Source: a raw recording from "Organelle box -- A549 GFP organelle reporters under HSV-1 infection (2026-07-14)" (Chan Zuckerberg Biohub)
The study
Live A549 human lung adenocarcinoma cells, each well carrying one GFP-tagged organelle marker, are left uninfected or infected with mCherry-tagged herpes simplex virus 1 (HSV-1) at MOI 3 and imaged on a spinning-disk confocal.

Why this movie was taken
It is one of 32 infected fields filmed with this marker (wells C6, D6), alongside 17 uninfected fields (A6, B6), in a collection made to record organelle reporters with and without infection. It was not chosen for what it shows. Four panels show one field: top left, GFP-ATP1B3 (plasma membrane marker), a maximum projection that may not span the whole cell depth; top right, label-free phase, one plane; bottom left, the virus's mCherry, which fills infected cells, one plane; bottom right, Hoechst (DNA), one plane. Six frames, at 0, 3, 6, 9, 12 and 15 h after virus was added; 0.351 µm per pixel. Cells can move, divide or detach unseen between frames. Fluorescence is shown at gamma 0.7 with fixed contrast, so the brightest parts can saturate; bleaching, drift and focus are uncorrected. Fields of one well may overlap.

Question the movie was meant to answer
Do the plasma membrane marker, cell shape, nuclei and viral mCherry signal change over 15 h after HSV-1 is added, and if so when and in which cells?

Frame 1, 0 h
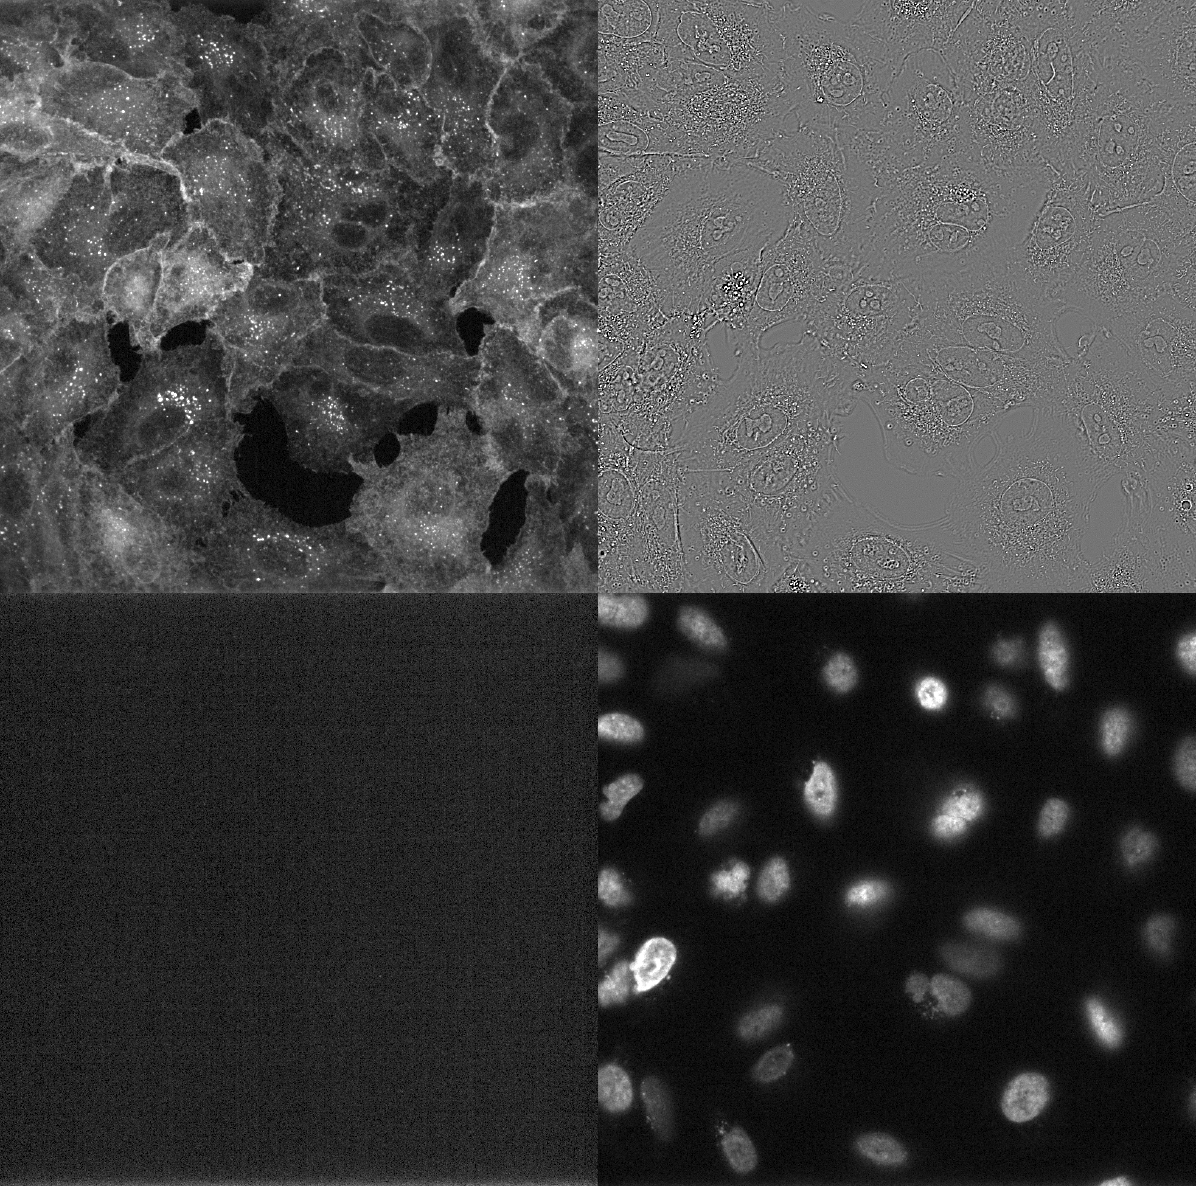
These A549 cells form a flat, nearly confluent epithelial sheet that is still in its starting state, with no detectable viral gene expression. GFP-ATP1B3 marks the β3 subunit of the Na,K-ATPase. β subunits help the catalytic α subunit fold and leave the ER, and the assembled pump exports sodium, imports potassium and so sustains ion gradients and cell volume. Here the marker spreads across the cell surfaces and traces ruffled edges and cell contacts, where membranes overlap or stand upright. Bright puncta cluster near many nuclei, probably endosomes, lysosomes or Golgi-derived carriers holding marker in transit. Expression varies between cells, and a few cell-free gaps remain.

Most nuclei are smooth ovals with prominent nucleoli in phase. A few are lobed or fragmented, and a few are compact or unusually Hoechst-bright; with virus only just added, these probably reflect existing aneuploidy, stress or death.

HSV-1 is known to fuse with cell membranes, send capsids to nuclear pores and express genes in immediate-early, early and late waves while replicating DNA in the nucleus. At MOI 3, about 95% of cells should receive an infectious particle if delivery is random. The mCherry panel shows only background, so the experiment now asks when each cell switches on viral expression, and whether its membrane, shape and nucleus change afterward.

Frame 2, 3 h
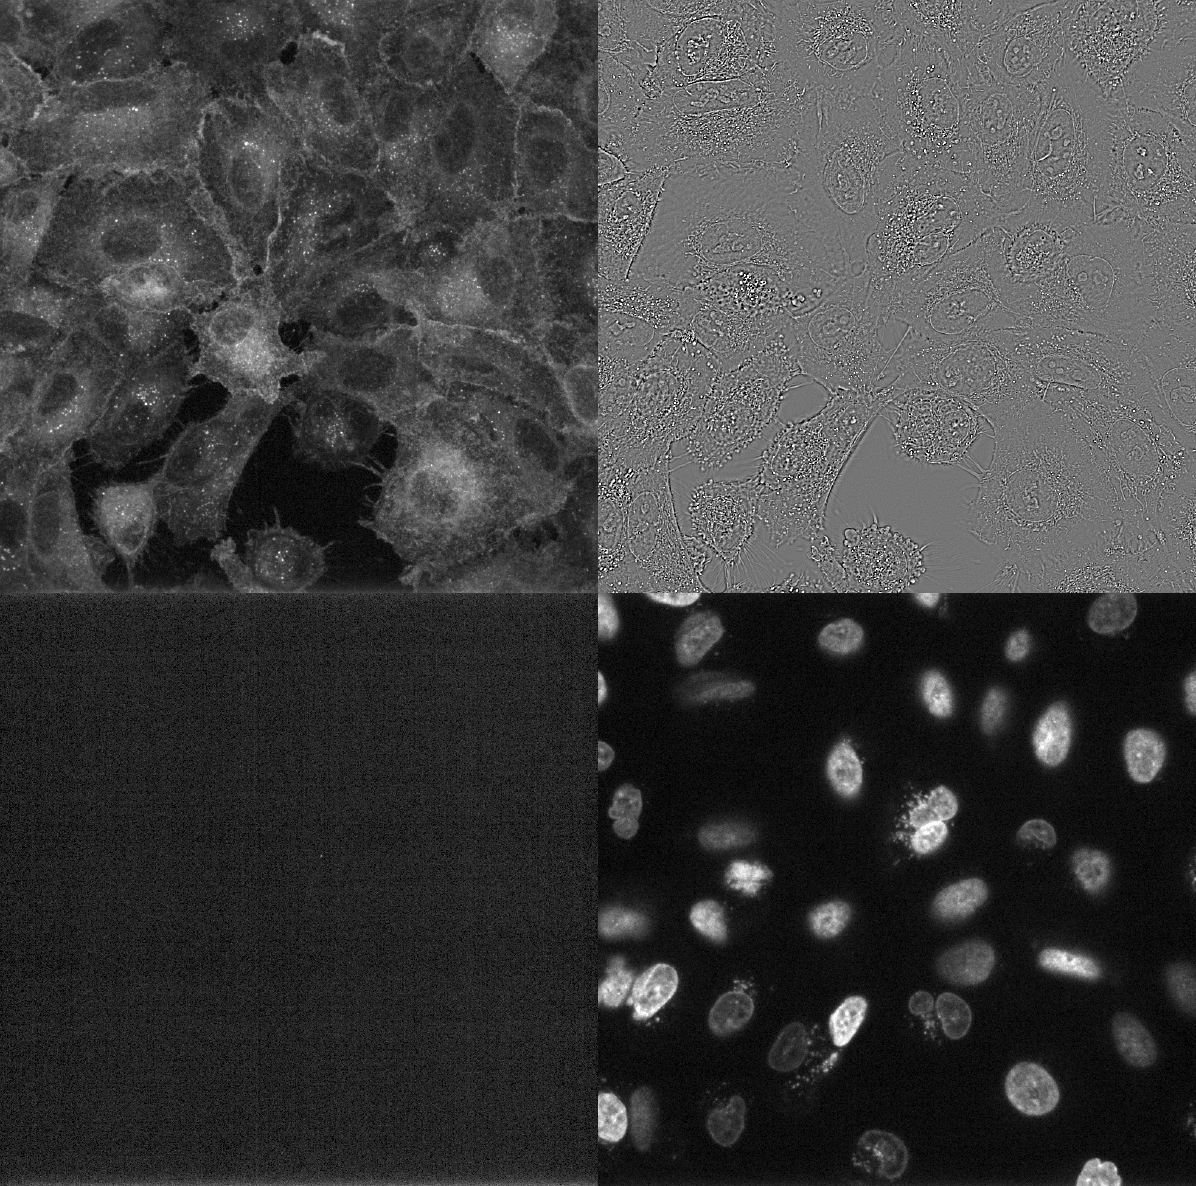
The sheet is loosening before any viral mCherry is detectable. Around the lower gap, several cells have pulled in their edges and narrowed or rounded, leaving thin ATP1B3-positive threads that look like retraction fibres. That gap has grown, while smaller ones elsewhere have closed, so cells are also migrating and total cell-free area rises only slightly, to about 5%. The retracted cells look more granular in phase. In three uninfected fields the gaps instead shrank over the same 3 h, which favours an early response to virus over normal motility, although handling of the infected wells could still contribute. Absent mCherry doesn't exclude infection, since the reporter must be expressed, mature and accumulate.

Many bright ATP1B3 puncta have dimmed or dispersed, and a few cells show stronger perinuclear signal. Uninfected fields lose bright puncta in the same interval, so this is probably bleaching, focus or a shared change in trafficking rather than an effect of virus.

Nuclei mostly remain intact. Extranuclear Hoechst dots, already beside one nucleus at 0 h, are now clear beside several, probably dye in lysosomes or cytoplasmic DNA; similar dots also accumulate in uninfected cells. Some nuclei show sharper rims, but uninfected nuclei show comparable ones, so chromatin margination by virus isn't established.

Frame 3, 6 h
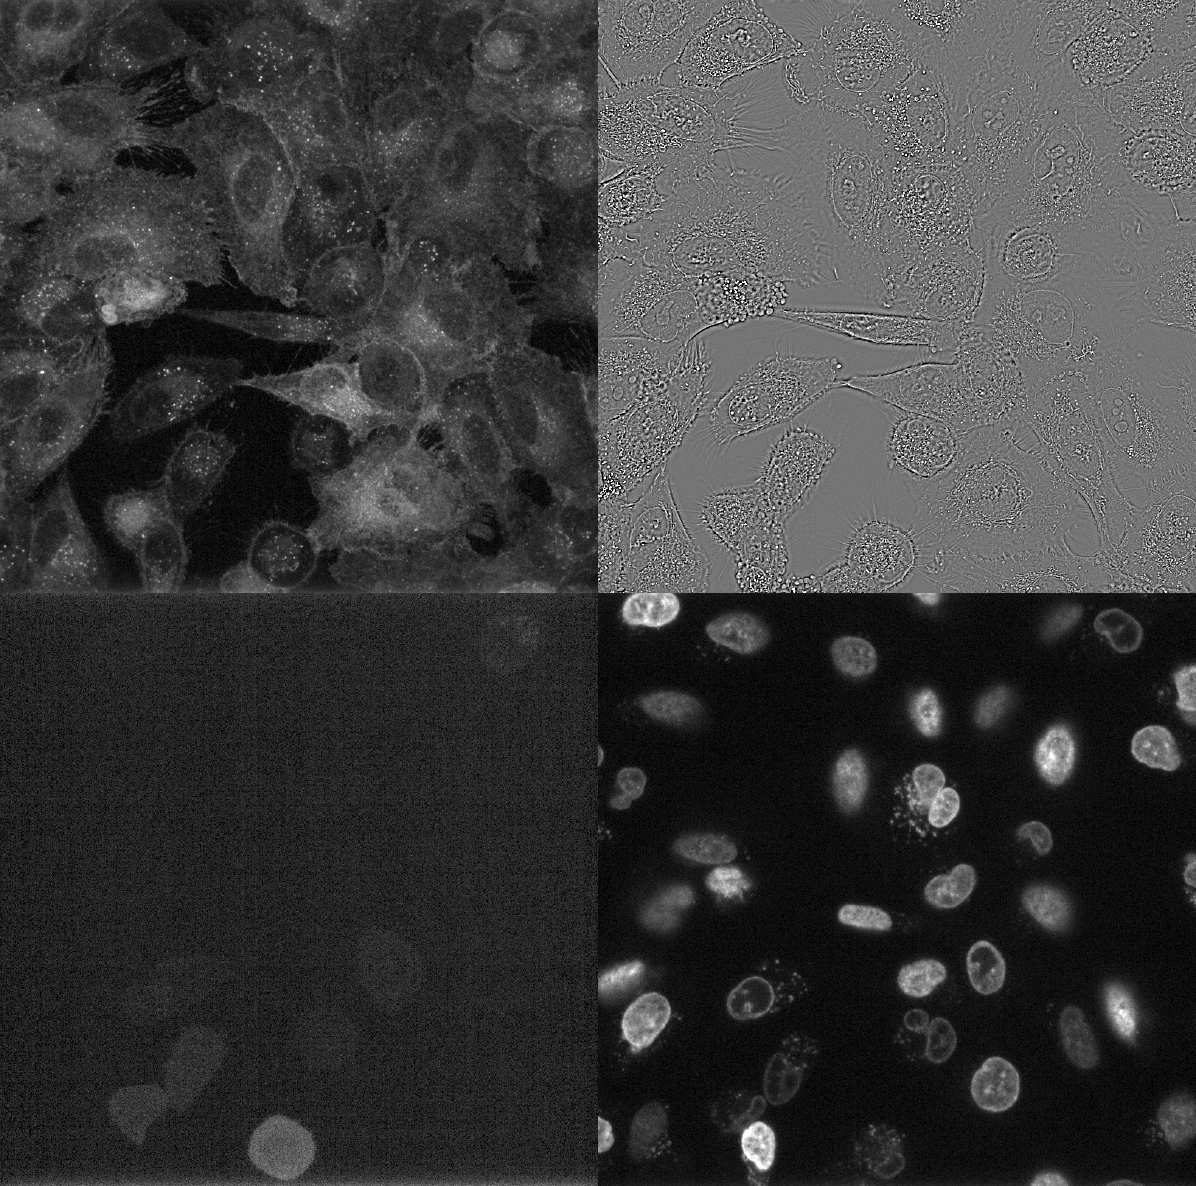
Viral gene expression is now detectable, in a minority of cells and unevenly: one rounded cell at the gap has the strongest mCherry, two neighbours less, and a few others only faint signal. The spread probably reflects different incoming doses and times of onset.

Most mCherry-positive cells have remodelled nuclei. Their Hoechst signal is thinned in the interior and concentrated in a rim, most clearly in two hollow nuclei near the gap. About a fifth of the measurable nuclei are now cleared like this, a state almost absent from uninfected fields. In other HSV-1 infections, expanding replication compartments push host chromatin outward (PMC6832731), and that probably explains this; viral DNA itself isn't resolved here. Several of these nuclei already had sharp rims at 3 h, which fits early margination, but comparable rims occur without virus, so the hollow interior is the firmer sign.

The brightest expressors were already retracted at 3 h, which favours a viral cause for that early change. The gap has since widened, but some mCherry-negative cells are also spindle-shaped or trailing fibres, so they may be infected below detection or responding to lost neighbours. ATP1B3 persists at infected cells' edges and in scattered puncta, without wholesale loss.

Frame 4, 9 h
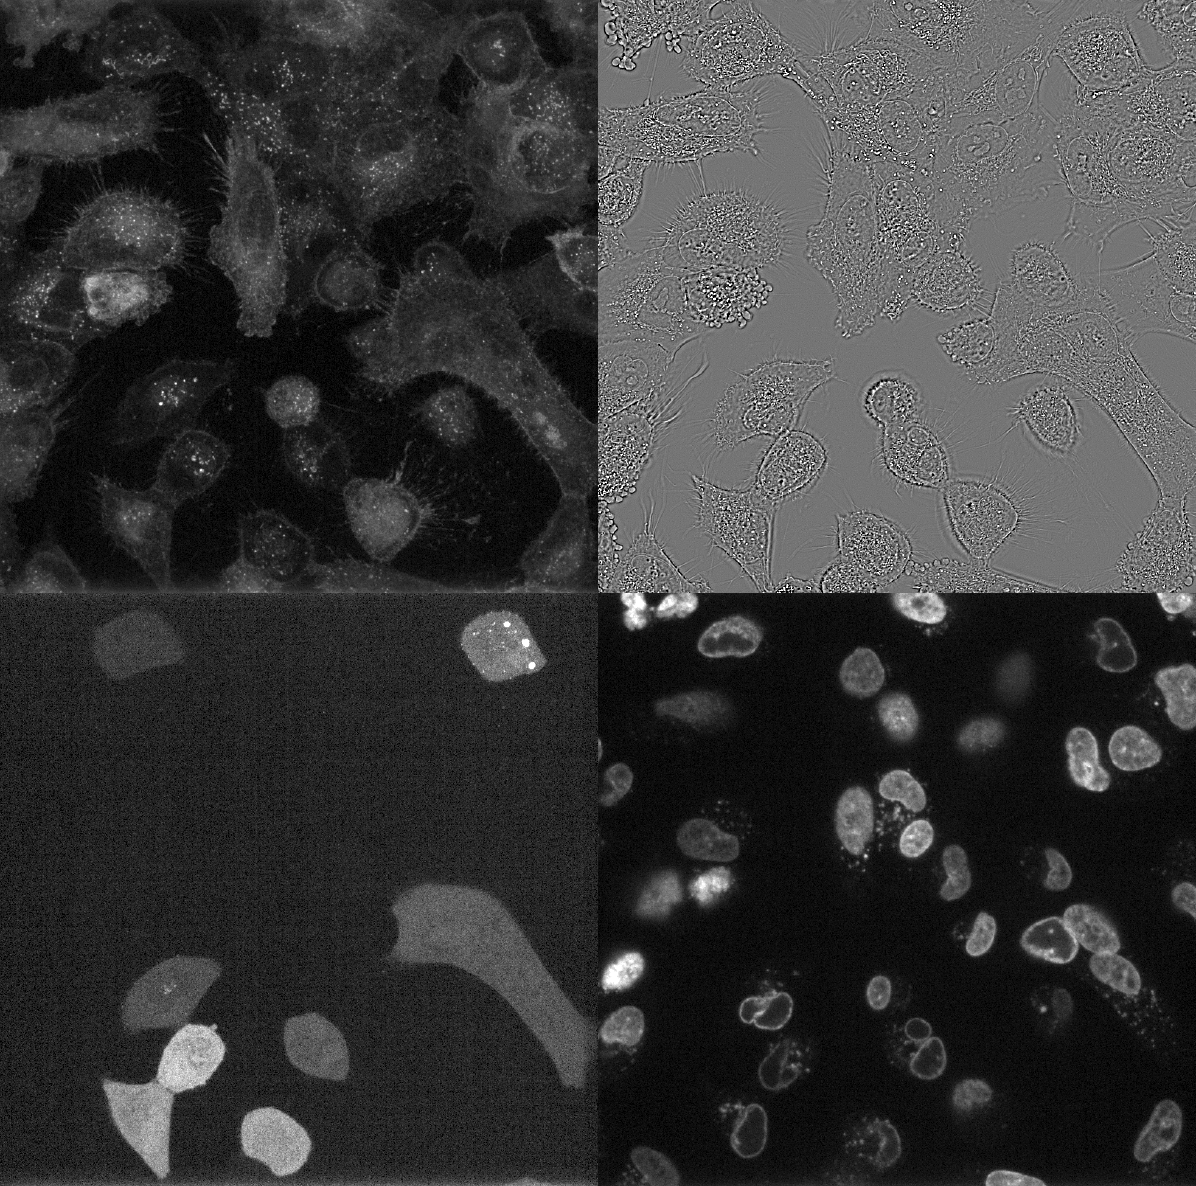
Viral expression has strengthened and spread to about eight cell outlines, but most cells remain mCherry-negative, so productive infection is still asynchronous. Onset again goes with nuclear remodelling: a cell in the upper left had an evenly filled nucleus at 6 h and now shows both faint mCherry and a cleared interior. The left gap cell's hollow nucleus has also become folded.

One large mCherry-filled cell encloses three nuclei, only one of them hollow. At 6 h the likely source was a round, faint outline of about 500 µm² around a single hollow nucleus, beside mCherry-negative neighbours; now mCherry fills about 2,000 µm² almost evenly, over all three nuclei. HSV-1 glycoproteins can fuse neighbouring cells, so fusion with less advanced cells is the likeliest reading, though the merger itself fell between frames and overlap isn't excluded.

Infected gap cells hold fewer, coarser ATP1B3 puncta near their nuclei, suggesting the pump subunit is collecting in endosomes or lysosomes. ATP1B3 signal over cell-covered area has dropped by about a quarter since 6 h, while uninfected fields barely changed. Bright mCherry puncta in one cell could be viral assemblies or reporter aggregates.

Retraction now extends well beyond expressors: several mCherry-negative cells have shrunk onto retraction fibres, and cell-free area has risen from about 10% to 28%. A corner cell with blebs and fragmented DNA looks apoptotic without detectable mCherry, so its link to infection is unclear.

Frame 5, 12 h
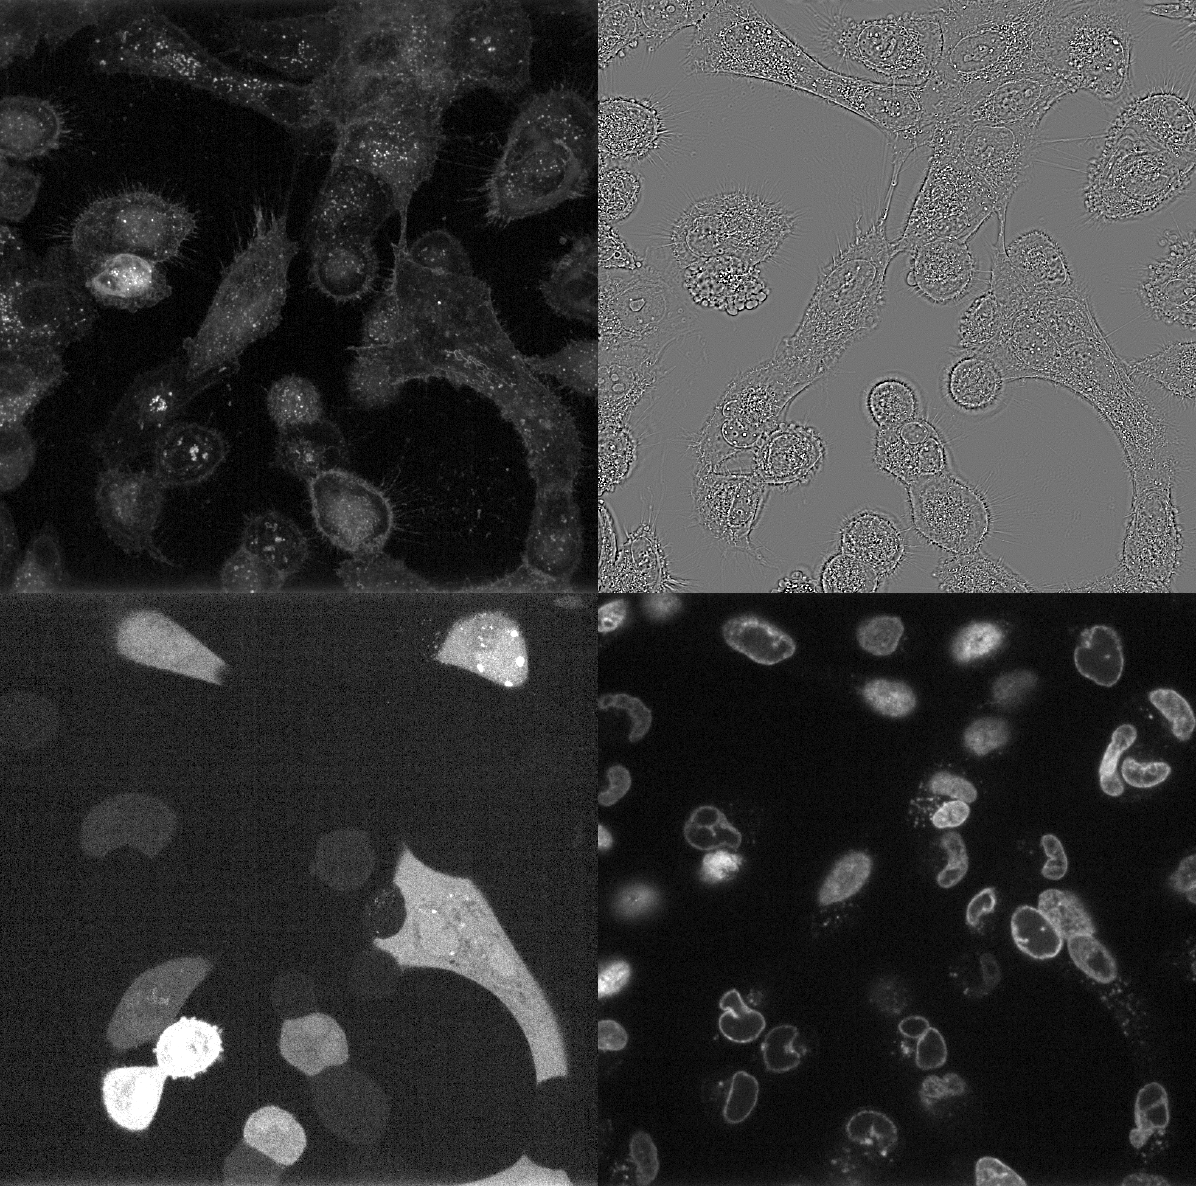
Viral expression has recruited a second set of cells, roughly doubling the mCherry-positive outlines to about sixteen. Most early expressors keep accumulating reporter and two gap cells now saturate, but the rounded cell that was brightest at 6 h has barely gained since 9 h, so early onset doesn't predict final output. Several newly faint cells, including isolated ones in the gap, were already retracted at 9 h. This supports infection below detection as one reason mCherry-negative cells shrink, although retracted cells at the right still lack signal.

Onset again accompanies nuclear remodelling: the cell touching the blebbed, DNA-bright cell had a filled nucleus and now has faint mCherry and a hollow, lobed one, consistent with expanding replication compartments.

The large multinucleate cell has brightened throughout and gained mCherry puncta. Its other two nuclei remain less cleared, as expected if they joined later.

The sheet has broken into islands and strands, probably through loss of adhesion and contraction; in infected fibroblasts, HSV-1 lowers expression of integrin-adhesion genes (PMC7925104). ATP1B3 persists at cell edges and in coarse perinuclear clusters of infected gap cells, but its signal over cell-covered area is now about 40% of the 0 h level, against roughly three quarters in uninfected fields. Trafficking is probably altered, and the marker is also being lost, perhaps because host shutoff stops its replacement.

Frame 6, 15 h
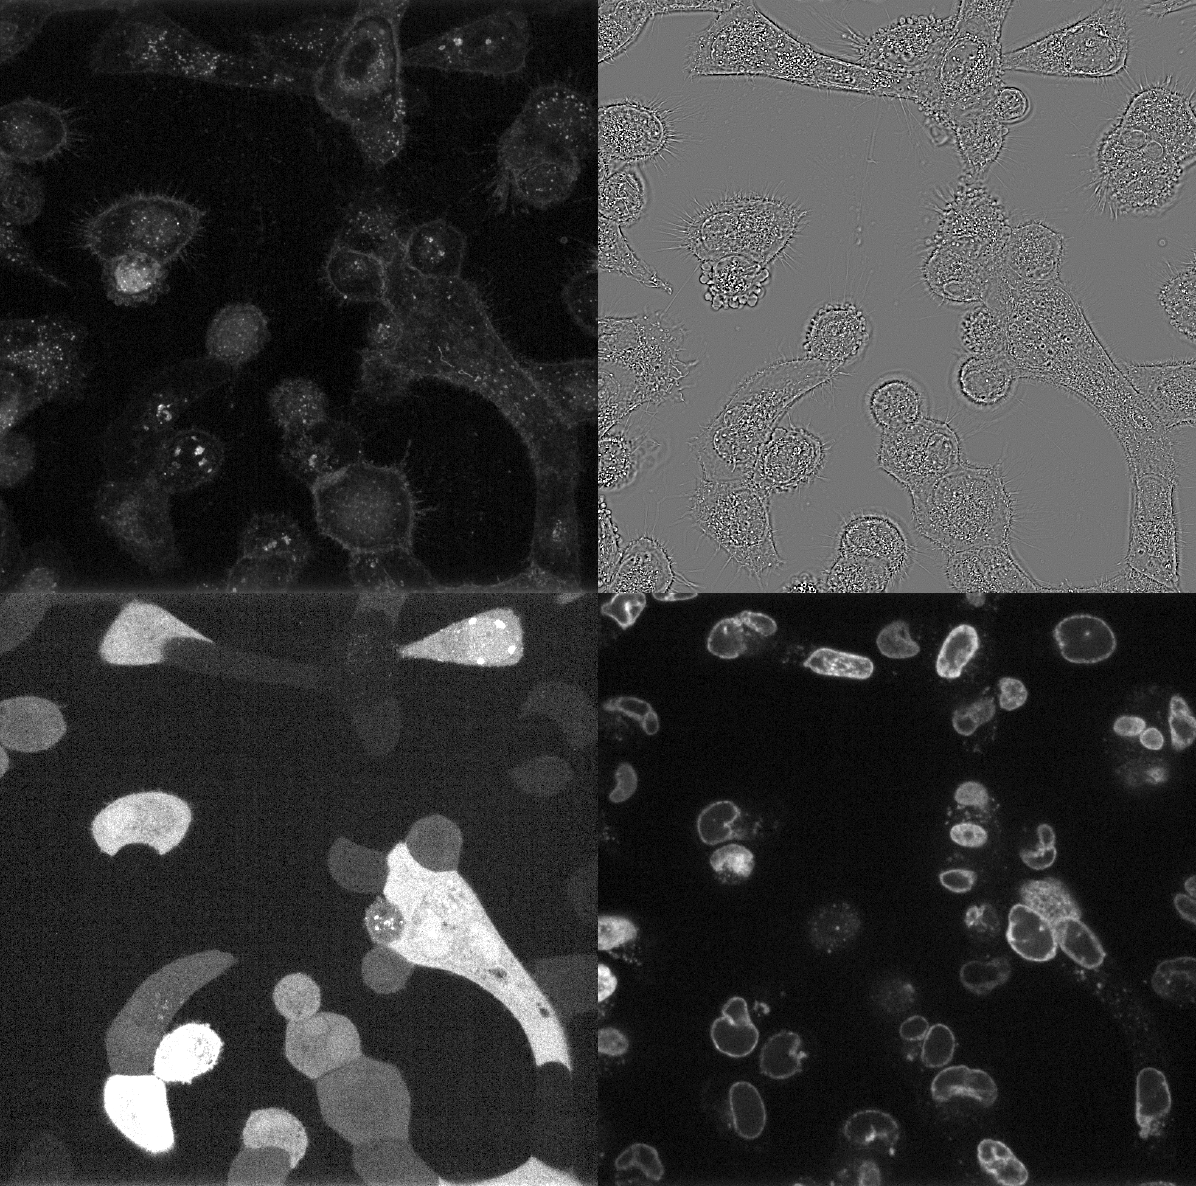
Viral expression now reaches most cells in view: mCherry-positive outlines have risen from about sixteen to well over twenty-five. The retracted pair at the right, unlabelled at 12 h, is now faintly positive, again suggesting that shrinkage can precede detectable reporter. The cell touching the blebbed, DNA-bright one went from faint to strong within 3 h, while that blebbed neighbour stays dark.

Nuclear remodelling follows the same spread. A nucleus in the upper strand and one in the lower chain now have rims and cleared interiors, whereas some negative cells at the left edge keep filled nuclei.

The central spindle cell has rounded up without mCherry, so undetected infection, lost attachment or early death are all possible. The lower-chain cell instead broadened, so infection does not simply shrink every cell.

mCherry steps sharply at contacts between expressors, arguing against widespread fusion. ATP1B3 still outlines many cells, and the upper-right expressor keeps the coarse clusters it already had at 12 h, consistent with altered endosomal trafficking. Overall the marker continues to fade, to about a third of its 0 h level over cell-covered area, while uninfected fields hold near 70%. mCherry-negative cells are as dim as expressors, so the loss does not follow the reporter cell by cell and may include cells infected below detection.

